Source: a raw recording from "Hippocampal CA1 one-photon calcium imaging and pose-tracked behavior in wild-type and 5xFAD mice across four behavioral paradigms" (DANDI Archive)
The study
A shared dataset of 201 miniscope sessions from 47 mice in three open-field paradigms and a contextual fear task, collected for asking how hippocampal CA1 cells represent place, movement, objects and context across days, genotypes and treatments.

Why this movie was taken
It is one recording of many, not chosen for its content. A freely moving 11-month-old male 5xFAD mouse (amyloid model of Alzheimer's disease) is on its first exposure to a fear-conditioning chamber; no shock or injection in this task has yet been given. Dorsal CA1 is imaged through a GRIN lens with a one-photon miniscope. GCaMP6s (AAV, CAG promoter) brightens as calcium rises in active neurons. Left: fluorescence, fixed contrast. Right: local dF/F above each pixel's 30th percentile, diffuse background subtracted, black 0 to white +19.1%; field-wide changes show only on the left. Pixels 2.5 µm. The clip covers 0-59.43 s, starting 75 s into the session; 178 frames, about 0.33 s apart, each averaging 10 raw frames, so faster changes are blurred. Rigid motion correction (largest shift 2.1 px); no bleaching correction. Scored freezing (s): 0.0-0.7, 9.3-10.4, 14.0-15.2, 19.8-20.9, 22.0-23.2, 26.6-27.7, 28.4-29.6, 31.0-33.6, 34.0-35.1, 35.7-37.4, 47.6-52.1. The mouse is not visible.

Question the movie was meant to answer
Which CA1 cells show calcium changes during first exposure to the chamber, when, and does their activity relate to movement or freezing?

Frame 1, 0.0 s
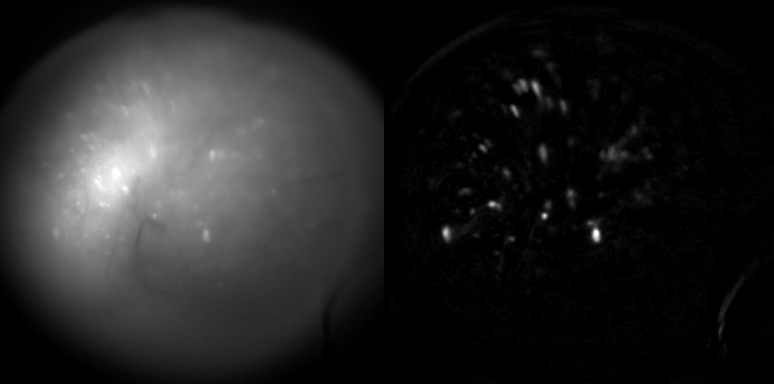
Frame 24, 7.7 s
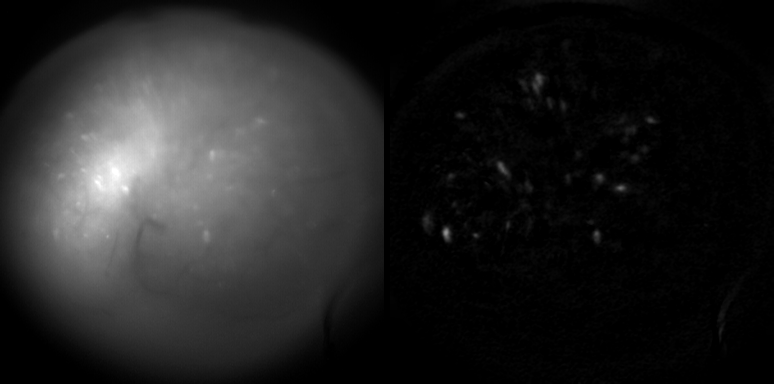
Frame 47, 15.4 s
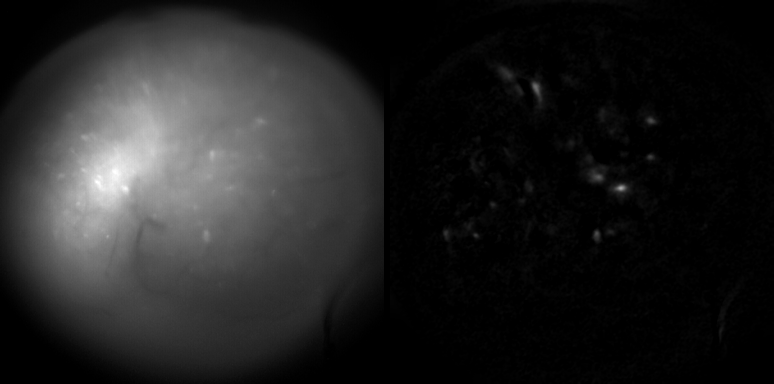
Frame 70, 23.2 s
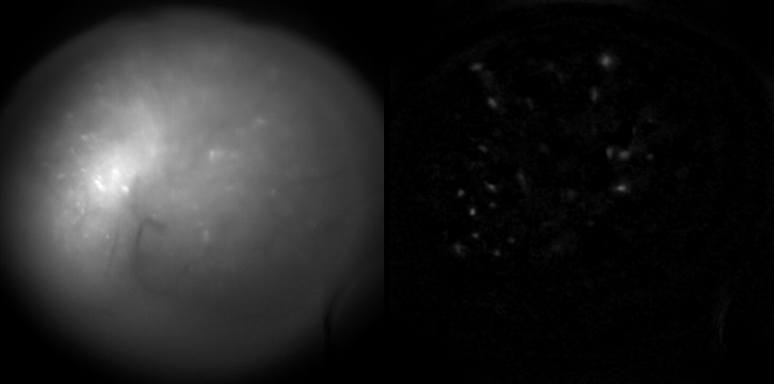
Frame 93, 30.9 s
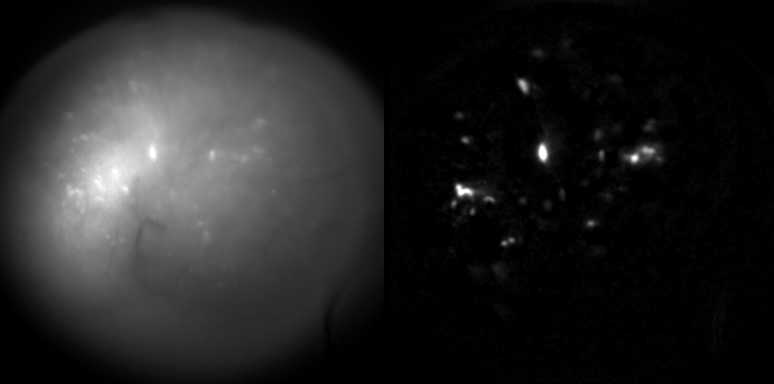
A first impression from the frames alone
A second recurring CA1 group, missed in the notes, dominates before about 29 s and then gives way to the core group. Seen in frames: much the same set is raised at 13.4, 21.8 and 25.2 s (upper-right column, right-hand pair, the cell above that pair, lower-edge cell). Part of it is visible at 1.7 s and residually at 26.9-28.5 s. The notes called membership at 21.8 s changing, but the positions match those at 13.4 s closely. From 30.9 s the core group (elongated cell, cell above it, far-side group) is the recurring set, and at 42.6 s the lower-edge cell fires with mostly other partners. Established: CA1 cells sharing inputs can reactivate as assemblies, and place cells can fire together when an animal revisits a place. Inference: the network may change its dominant assembly about half a minute into the clip, through a new location, a new behaviour or reorganisation in a novel context. Caution: the right-hand pair returns at 45.0 and 55.4 s and the elongated core cell is raised at 0.0 and 8.4 s, so the switch is not exclusive.

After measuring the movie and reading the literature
Two groups of hippocampal cells, switch unproven
In a mouse exploring a new chamber, six hippocampal sources picked by eye lit up together three times in the first half minute and a different set did so later, but part of the first set returned at 50 seconds and not all shuffle tests support the grouping, so a network switch is not shown.

Needed but impossible here: a test against the mouse's position, a test over the full session, and proper source extraction. So cause and mechanism are untested, and everything below concerns one minute of one mouse.

The mouse is meeting a chamber for the first time, and separate groups of CA1 cells brighten together for a second or two. Six sources picked by eye all rise (6 of 6) at three of three named events, 13.1, 21.8 and 25.2 s, and the core sources do not. They are visible in raw fluorescence. With sources 50 um apart, population patterns at the three events correlate 0.42-0.56, and about zero with 30.9 s. A search over the whole clip without named frames picks the same three events (p 0.004 and 0.012).

Other tests go against a tight group. At 75 um spacing the search picks a different triple (p 0.26), and inside the first 38 s it does not find this triple. No early-event template significantly matches another early event (0 of 6). Pairwise membership is at chance, with 3 of 70 sources in all three events. Random triples of cells recur as often as three members in 25% of draws. Blind ICA finds neither set. The resemblance is therefore seen, but how far it exceeds chance depends on the test.

The switch is not shown. Three of the six return together at 50.0 s, in freezing; two core cells already rise at 26-27 s; a perfect three-then-three order has chance 0.05; similarity does not fall significantly with time gap (p 0.27). Activity also rises greatly after 39 s.

Could the processing have made it? Display and movement are unlikely (shift 0.2 px or less per axis). Projection of scattered light probably makes part of the group look like more cells than it is: the column is a continuous streak and the pair is merged. Averaging 10 frames can merge events up to 0.33 s apart into one. Excerpting one minute may create the apparent 'before and after'.

In other movies, generic pattern recurrence passes one shuffle test in 4 of 5, but the search-corrected triple test passes in 0 of 5 and the pair test in 1 of 5. No claim about genotype follows.

Best explanation, inferred: place- or behaviour-tuned cells (about 65%), with chance plus selection at about 15%. The record does not report it; no dataset paper was found. Nearest opened paper, PMC9793868, already extracts recurring CA1 ensembles during context exploration. Only an unproven change within one minute would be new.

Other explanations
1) Chance overlap of independently active cells plus selection by eye (about 15%). For: checks and the first-38-s search in a check. Against: a check and the whole-clip search at 16 and 20 px spacing. 2) Reorganisation of the dominant assembly in a novel context (about 5%). For: three early-set events precede three core events. Against: that order has chance 0.05; partial return at 50.0 s; two core cells rise at 26-27 s; no similarity-lag trend (p=0.27). 3) Ripple-like internal reactivation (about 5%). For: the 50.0 s return in freezing; 21.8 and 30.9 s lie within 0.2 s of freezing onset. Against: population rises are not raised before freezing onsets (p 0.38-0.80); no LFP; 0.33 s frames. 4) Optical crosstalk or neurites counted as several cells (about 8% for the whole group, likely for part). For: (215,60)-(204,94) is a continuous streak and the right-hand pair is merged; the recurrence weakens at 30 px spacing. Against: (102,204) lies over 100 px away, and members dissociate in time. 5) Motion, focus or display artefact (about 2%): shift <=0.2 px per axis and the set is in the raw panel, but 25.2 s coincides with a field-wide brightness gradient.

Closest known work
Nearest opened: PMC9793868 (passages read), CA1 calcium imaging during context exploration with ensembles extracted by NMF from synchronous activity and matched between days, beside a CPFE behavioural experiment; same kind of recurring ensemble, but across sessions. Left as new: only a possible early/late change within one minute, not established here. PMC12517686 (passages read): voltage imaging, synchronous CA1 ensembles in novel exploration in immobility and locomotion, at 25 ms; no change of set seen in the passages read. PMC8775446 (passages read): miniscope CA1 on a novel track, 25.1% of place fields at first visit and 23.1% within the first minute; the ordinary mechanism, single-cell. PMC12405281 (passages read): one-photon CA1 in 5xFAD in fear conditioning, network-spike measures; no identified assemblies in the passages read. PMC5575492 (abstract only): theta-paced flickering between place maps after a cue switch, model.

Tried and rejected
Against or null: blind ICA for either set (may lack power with about three events); early-event templates, 0 of 6 cross-matches above shuffle; binary pairwise overlap; search-corrected triple within the first 38 s and at 30 px spacing; triple (215,60), (218,153), (102,204) against random triples, 25% as good; lag trend; freezing-onset locking. Core set: 30.9, 39.0 and 45.3 s correlate 0.51-0.75 at 16-20 px spacing but only 0.06-0.38 at 30 px, and its templates mostly miss threshold too. Motion and focus rejected at the frames checked. A check returned nothing and a check failed.

